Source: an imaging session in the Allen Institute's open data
# One picture tips a seesaw among the inhibitory cells of visual cortex

Watch several hundred inhibitory neurons in the visual cortex of a running mouse, and about half of them brighten together for ten or twenty seconds at a time. The swells look like waves of arousal. In this mouse, many were set off by a photograph.

The animal saw eight pictures. Whenever one of them was being repeated, a small group of mostly deeper interneurons lost much of its response, and a much larger group climbed over the next four seconds and stayed high. A blank screen did the same. Much of the inhibitory population was therefore most active under a picture whose flashes gave one of the weakest responses. One possible reason is that inhibitory cells inhibit one another.

## The circuit and the experiment

Cortical interneurons fall into a few families. Parvalbumin cells track and restrain the firing of nearby excitatory cells. Somatostatin cells inhibit most other cell classes, including other interneurons. VIP cells chiefly inhibit somatostatin cells (reviewed in Dipoppa et al., 2018, Neuron). Layer 1, at the surface, holds further types. Here all families carried the calcium indicator jGCaMP8s. They could be watched together but not told apart, so every family name given to them below is a guess.

The recording covers one hour in the primary visual cortex of one four-month-old female, in eight planes from 24 to 300 µm deep, each sampled 9.5 times a second. It yields 423 cell bodies, leaving out cells near the drifting edge of the field and likely duplicates. The glow of surrounding fibres, the neuropil, was subtracted in full, and slow drifts in brightness were removed. Activity is mostly given in SD, each cell's own standard deviation over the hour.

The mouse was still in training on a change-detection task. A picture flashed for a quarter of a second every 0.75 s, with grey between flashes. After a block of repeats, typically ten seconds long, the picture changed, and a prompt lick earned water. For 35 minutes the mouse caught 85% of changes, licking after about 0.43 s. She also licked at 18% of the repeats that followed a pause in licking, and at 7 of the 16 sham changes that the task set as a test. After minute 40 she caught only 8% of changes. She ran for 89% of the hour, so the same pictures reached a running animal both while she worked and after she had largely quit.

## One picture raises half the cells and lowers a seventh

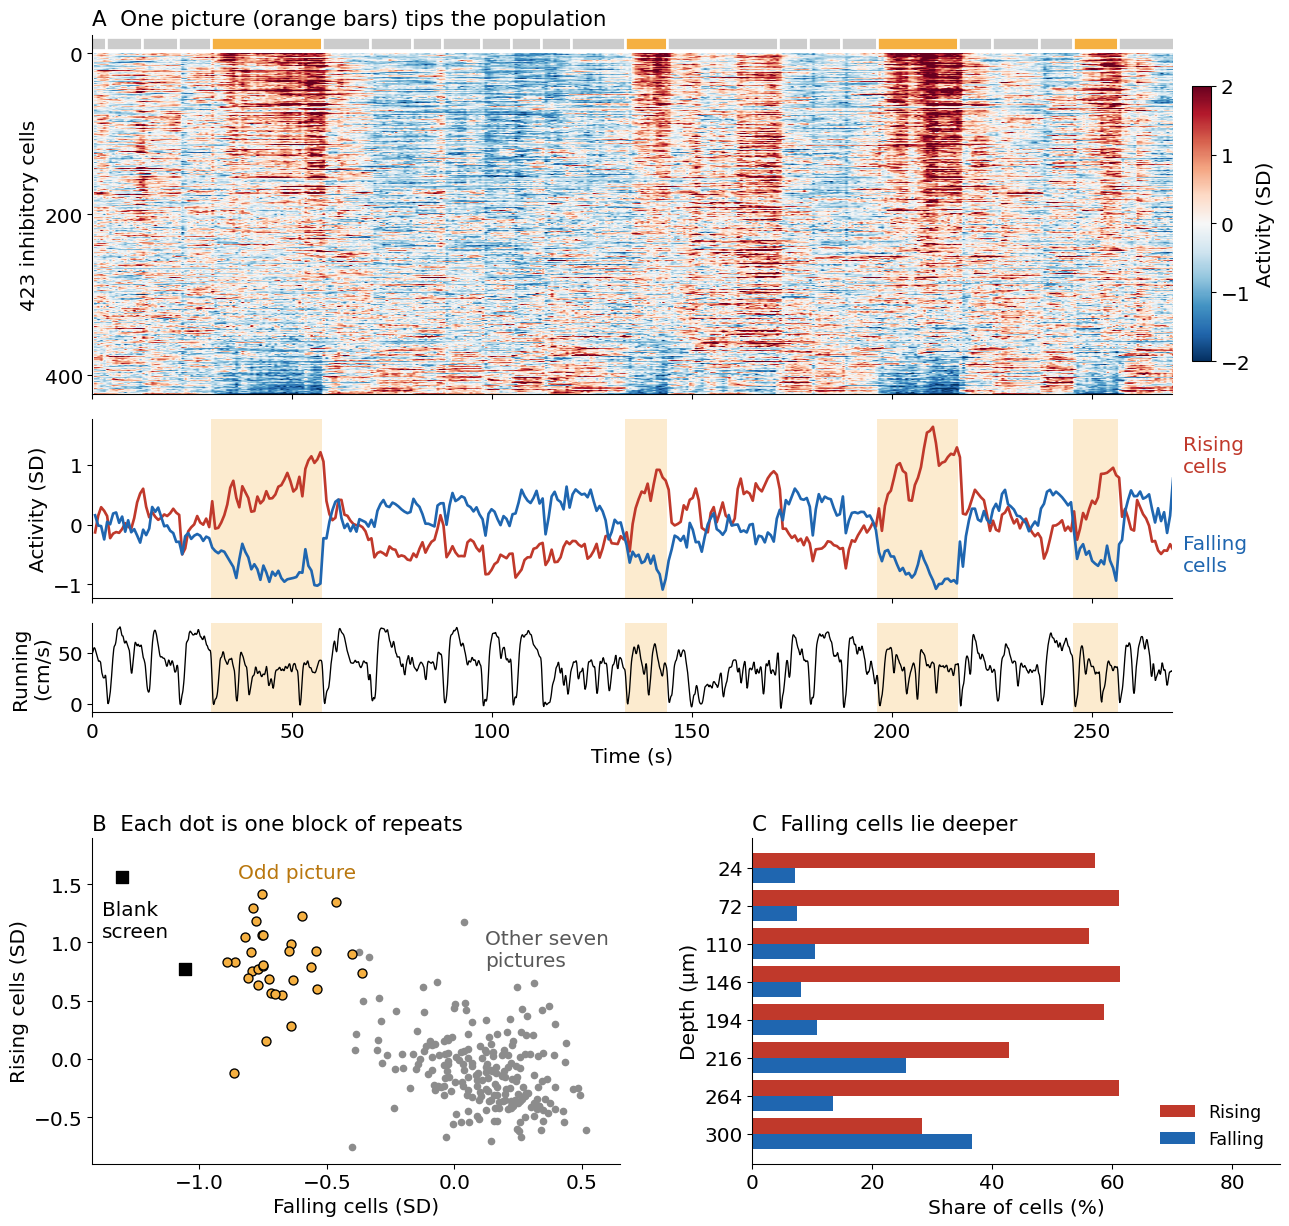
The odd picture, number 62 in the Allen set, raised the sustained activity of 227 cells (54%) above their level under the other seven. It lowered that of 63 cells (15%). I will call these the rising and the falling cells. The median rising cell gained 19% of its baseline fluorescence and the median falling cell lost 13%. The next most effective picture raised 131 cells. Panel A shows four and a half minutes, with cells ordered by their response to the odd picture.

The two groups differed in other ways. Falling cells pulsed with each flash of the other seven pictures, by a median of 0.42 SD. Rising cells rippled much less, by 0.06 SD, or about 0.15 SD if less neuropil is subtracted. Falling cells made up 25% of the cells deeper than 200 µm and 9% of those above (panel C). Rising cells were common at every depth, though least so in the deepest plane. The groups were intermingled, and they are the two ends of a continuum.

The split lasted all hour. Of 194 cells that rose during the first 35 minutes, 193 rose again after minute 40, when the mouse had quit. Of 53 that fell, 51 fell again. Misaligning the picture sequence in time produced at most one rising cell.

Running does not explain it, since speed averaged 43 cm/s under the odd picture and under the rest. Nor does a change in the light passing through the tissue: the neuropil brightened about equally around both groups while their cell bodies moved in opposite directions. A lighter subtraction of the neuropil still leaves 246 rising and 48 falling cells.

## Ordinary pictures seem to hold the rising cells down

Rising cells did not need the odd picture in order to rise. During the 20 s of blank screen before and after the task, with the mouse running, the population sat at the same end of the seesaw (panel B above). In the two blanks, 72% and 92% of rising cells were above their level under ordinary pictures, and 87% and 94% of falling cells were below it. What looks like a preference for one picture is probably suppression by the other seven.

The odd picture drove the falling cells poorly. Their pulse was 0.14 SD, against 0.33 to 0.50 SD for the others. It also gave the smallest flash response in the inhibitory neuropil. A weak flash response was not enough, however. A second picture gave a neuropil response nearly as small, yet it drove the falling cells normally and held the rising cells at their lowest.

Whether the falling cells do the suppressing is unknown. Apart from the odd picture, which defines them, the two groups did not reliably move in opposition. From flash to flash, with picture, running and licking accounted for, they correlated at −0.18, but at +0.15 with a lighter subtraction of the neuropil. Their weak opposition across blocks of the other seven pictures also vanished with that subtraction. The pictures might act on the two groups through separate routes.

Other work supplies a candidate circuit. Somatostatin cells prefer high contrast, whereas VIP cells prefer low contrast and are suppressed by strong stimuli (Millman et al., 2020, eLife). In this task, VIP cells are suppressed by familiar pictures and ramp up between flashes (Garrett et al., 2020, eLife). Here 116 cells ramped up during the grey gaps, among them 81 rising cells and only four falling cells.

My guess is that the falling cells are largely somatostatin cells, and that the odd picture offers little contrast in the part of the screen this patch of cortex sees. The rising cells are too numerous to be VIP cells alone. They may include layer 1 and parvalbumin cells, all freed from the same inhibitor. Neither the pictures nor the connections were available to check this.

## Calcium shifts quickly in the falling cells and slowly in the rising cells

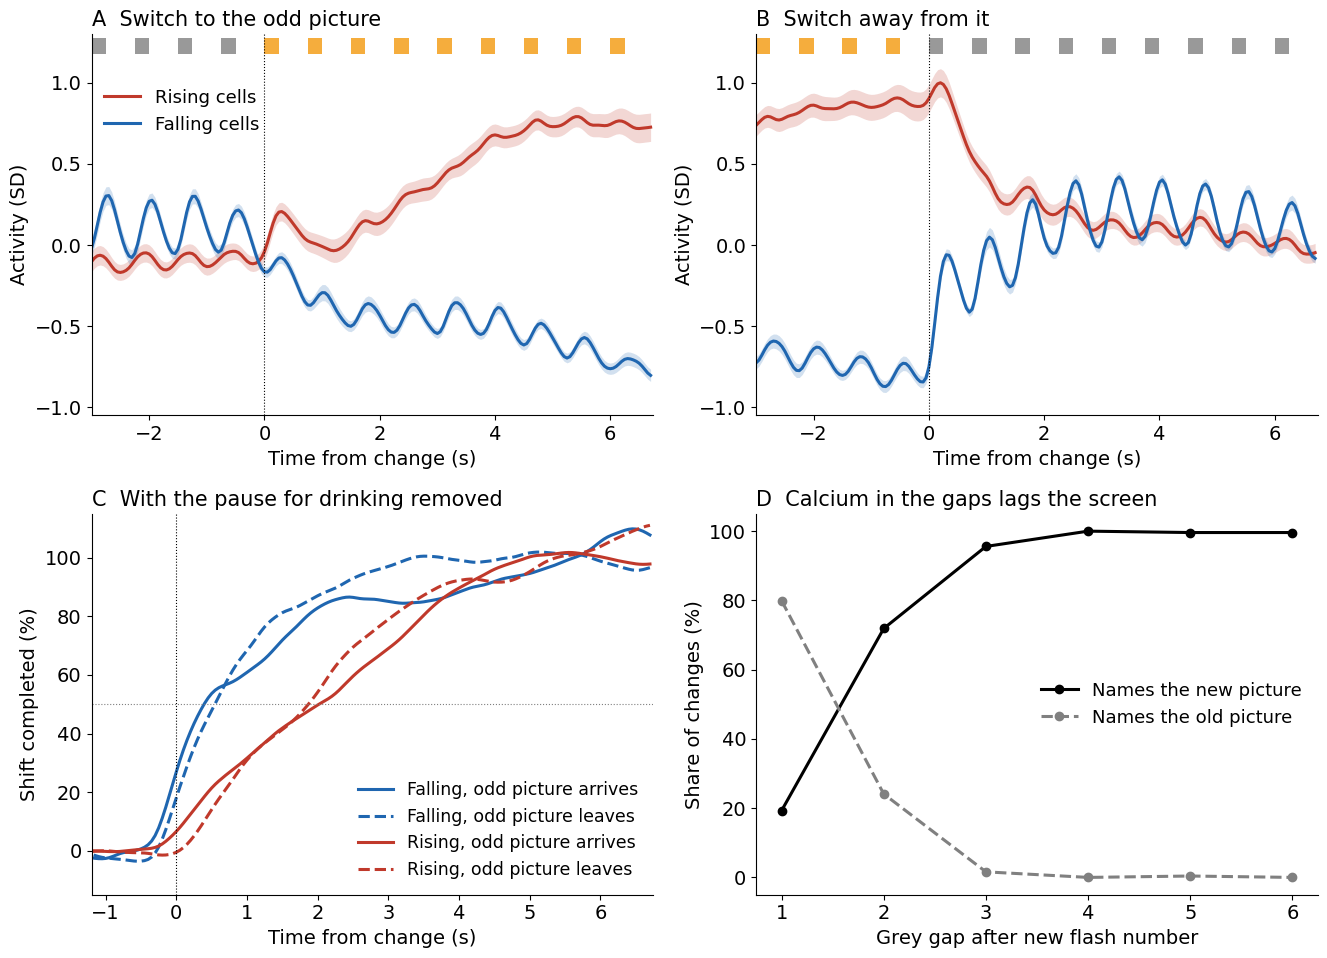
When the odd picture arrived, falling cells completed half their drop in about 0.75 s. Rising cells needed about 2.7 s and levelled off only around the sixth or seventh flash (panel A). When it left, falling cells were halfway back in 0.35 s and rising cells in 1.0 s (panel B).

The rising cells' slow climb and quick descent owe much to the mouse. She halted to drink after about half of the changes, and halting lowers these cells, which delays a climb and hastens a descent. Comparison with changes between ordinary pictures, where she halted too, removes this effect (panel C, averaged over each flash cycle). Rising cells then took about 2 s to get halfway in either direction, with 95% intervals of 1.2 to 2.7 s going up and 1.5 to 2.3 s coming down. Falling cells took about half a second each way.

The difference in pace was not special to the odd picture. Between ordinary pictures, too, rising cells took longer to get halfway to their new levels, about 1.3 s against 0.5 s. Their calcium signals faded over about 2 s, and those of falling cells over about 1 s. With that fading allowed for, the rising cells' estimated firing made about two-thirds of its shift by the end of the first flash and gap. They could also brighten within a second when the mouse resumed running, but a brief burst of spikes can fill even a slow signal quickly.

Slow clearance of calcium may therefore explain much of the climb, and the lag does not show that one group drives the other. A real build-up of firing remains possible, because the fading was estimated from these same signals. VIP and parvalbumin cells are known to gain responsiveness over several seconds of high-contrast stimulation (Heintz et al., 2022, Nature Communications).

## Almost every cell carries the picture

The seesaw is the largest part of a richer pattern. In 417 of the 423 cells, the sustained level depended on which picture was being repeated. In the median cell, the picture explained 34% of the variation between blocks, against 2% by chance. The gap between a cell's best and worst picture was typically about four times its ripple with each flash.

Averaged over pictures, flashes excited 252 cells, suppressed 77 and left 94 unmoved. These counts depend on the neuropil, and a lighter subtraction makes them 360, 32 and 31. Yet 92 of the 94 unmoved cells still held different levels for different pictures, and nearly half had flash responses that differed between pictures and cancelled in the average.

Tuning was broad. Median sparseness was 0.22, on a scale where 0 means equal activity for all pictures and 1 means activity for only one. Together, though, the cells were precise. Once a block was established, their activity late in a single grey gap identified the picture 99.9% of the time in held-out data, where chance is one in eight. Cells in the top 100 µm alone reached 93%.

This pattern lagged the screen (panel D above). In the gap after the first flash of a new picture, it still named the old picture about four times in five. A faint trace of the old pattern lasted about seven seconds. The new picture had nonetheless arrived, since the step in activity during its first flash identified it 95% of the time.

The cells' calcium thus holds a running average of recent pictures, with each flash adding a fresh step. But calcium outlasts spikes. With its fading allowed for, the first gap named the old picture only 11% of the time, no better than chance. The lag should not be taken as evidence of working memory.

## Stopping lowers both ends of the seesaw

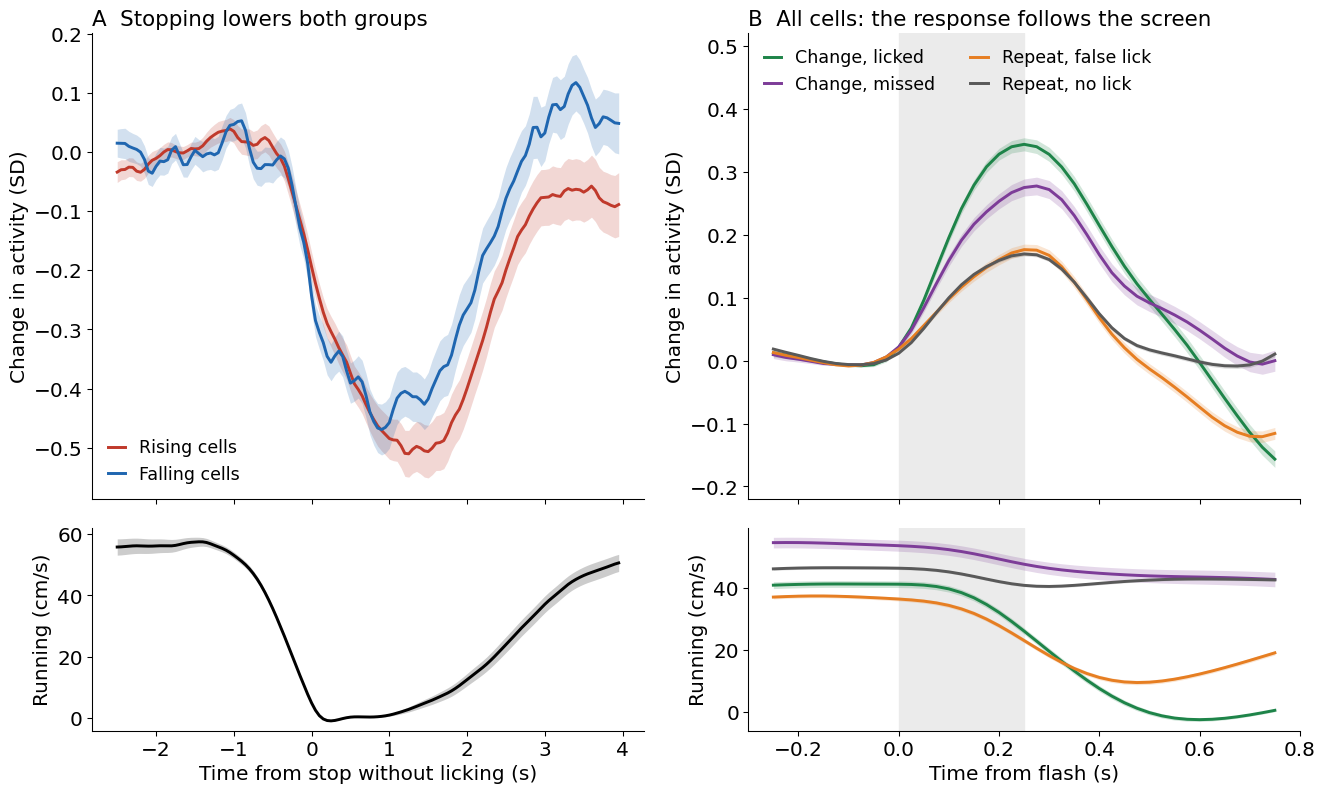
In the later part of the hour the mouse made 83 brief stops without licking. These lowered 296 cells (70%) and raised 23 (5%), about 0.4 s behind the wheel. Rising and falling cells dropped alike, by 0.44 and 0.41 SD (panel A). A cell's place on the seesaw said little about its response to stopping (correlation −0.04). Depth mattered more: the median drop was 0.19 SD in the top 100 µm and 0.69 SD below 250 µm.

Movement of the brain may contribute to the dimming, but it is unlikely to be the whole explanation. The diffuse neuropil dimmed too, and the falling cells' pulse to each flash shrank at rest, from 0.39 to 0.22 SD.

Pictures thus set the balance between the groups, while running lifts both. If the falling cells are somatostatin cells, this goes against the simple scheme in which running excites VIP cells and so silences them. It agrees with reports that running raises all the main families during visual stimulation (Pakan et al., 2016, eLife). Shared excitation or a neuromodulator is the probable cause.

Reward looked much like another stop. While the mouse halted to drink, 277 cells fell and only 15 rose, in a pattern resembling the unrewarded stops (correlation 0.59). The falling cells were an exception and barely dipped, probably because the new picture was driving them. Reward activates most VIP cells early in the learning of an auditory task (Szadai et al., 2022, eLife). No such widespread signal appeared here, although stopping could have masked one.

## The cells report real changes, and give little warning of false licks

A changed picture evoked a larger response than a repeat of that same picture in 158 cells (37%), and a smaller one in five. The average response was 0.29 SD for changes the mouse caught, 0.23 SD for changes she missed and 0.15 SD for repeats (panel B above). Excitatory input that has adapted to the old picture and is fresh for the new one would produce this. The advantage of caught over missed changes is less secure, because most misses came late in the hour, when responses to repeats were smaller too.

False licks are more telling. If the mouse licked because her visual cortex had mistaken a repeat for a change, these cells might have responded as they do to a change. They hardly did. Repeats that drew a lick evoked 0.147 SD, and repeats that did not evoked 0.146 SD. On a scale where 0.5 is chance and 1 is perfect, the population's change signal separated caught changes from repeats at 0.97 and missed changes at 0.91. For false licks it reached only 0.55.

Activity before the flash did forecast a false lick modestly, at 0.65. But the mouse had already slowed, running at 37 cm/s before false licks and 46 cm/s otherwise. Her running and the recent history of licks and pictures forecast the lick at 0.71, and the cells added nothing to that. Neither her guessing nor her eventual quitting could be traced to errors in this change signal, which went on reporting changes she no longer answered.

## Shallow cells have rare, shared surges

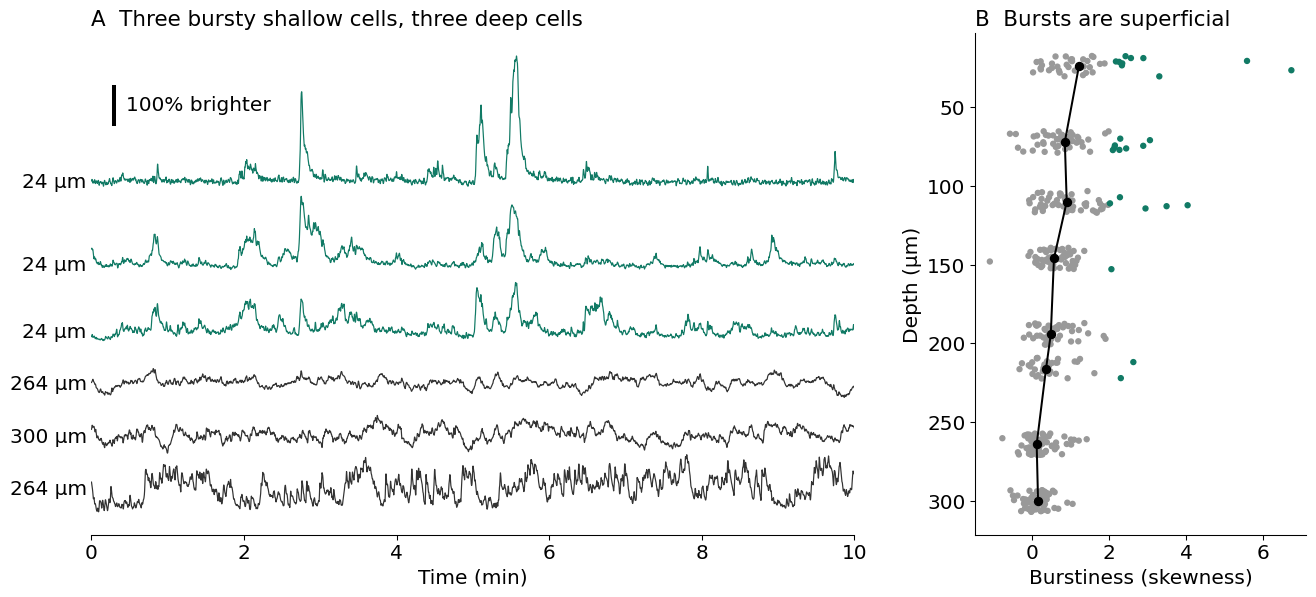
Single events in these cells were slow. The median cell produced about two large calcium events a minute, each about 3.6 s wide, though both figures depend on what counts as an event. Each probably reflects a train of spikes. Their form changed with depth. Deep cells wandered above and below a middle level, as continuously firing cells would. Shallow cells more often rested low and then surged (panel A shows selected examples). Skewness, which measures how far rare peaks dominate a trace, had a median of 0.96 in the top 100 µm and 0.15 below 250 µm.

Of the 26 burstiest cells, 23 lay in the top 110 µm (green in panel B). They tended to surge together. During the task, at least six were strongly active at once in 14 episodes totalling 51 s, whereas independent timing gave at most about one second. Most episodes came in the first half hour, though the shallow planes also dimmed as the hour went on. Five began under the odd picture, about three times its share of the time, and the rest under several other pictures.

The odd picture thus favoured these surges but was not needed for them. They may reflect arousal, delivered by neuromodulatory or long-range fibres near the surface. Interneuron types are known to differ systematically in their sensitivity to brain state (Bugeon et al., 2022, Nature). The largest shared fluctuation left unexplained by pictures and behaviour also involved the rising cells, and hardly touched the falling cells. Rising cells may therefore answer to two inputs, internal state and relief from visual suppression. Without a pupil measurement, I cannot exclude that the odd picture also arouses the mouse.

## What one session can say

In this patch of cortex, the picture on the screen explained more activity than running and licking did in 83% of cells. That figure belongs to a mouse who seldom stood still, and one session cannot show whether training built the seesaw or merely exposed it.

The proposed circuit makes two predictions. Molecular labelling should find somatostatin in most falling cells and in few rising cells. And a patch of cortex that views another part of the screen should tip for whichever picture is emptiest there.

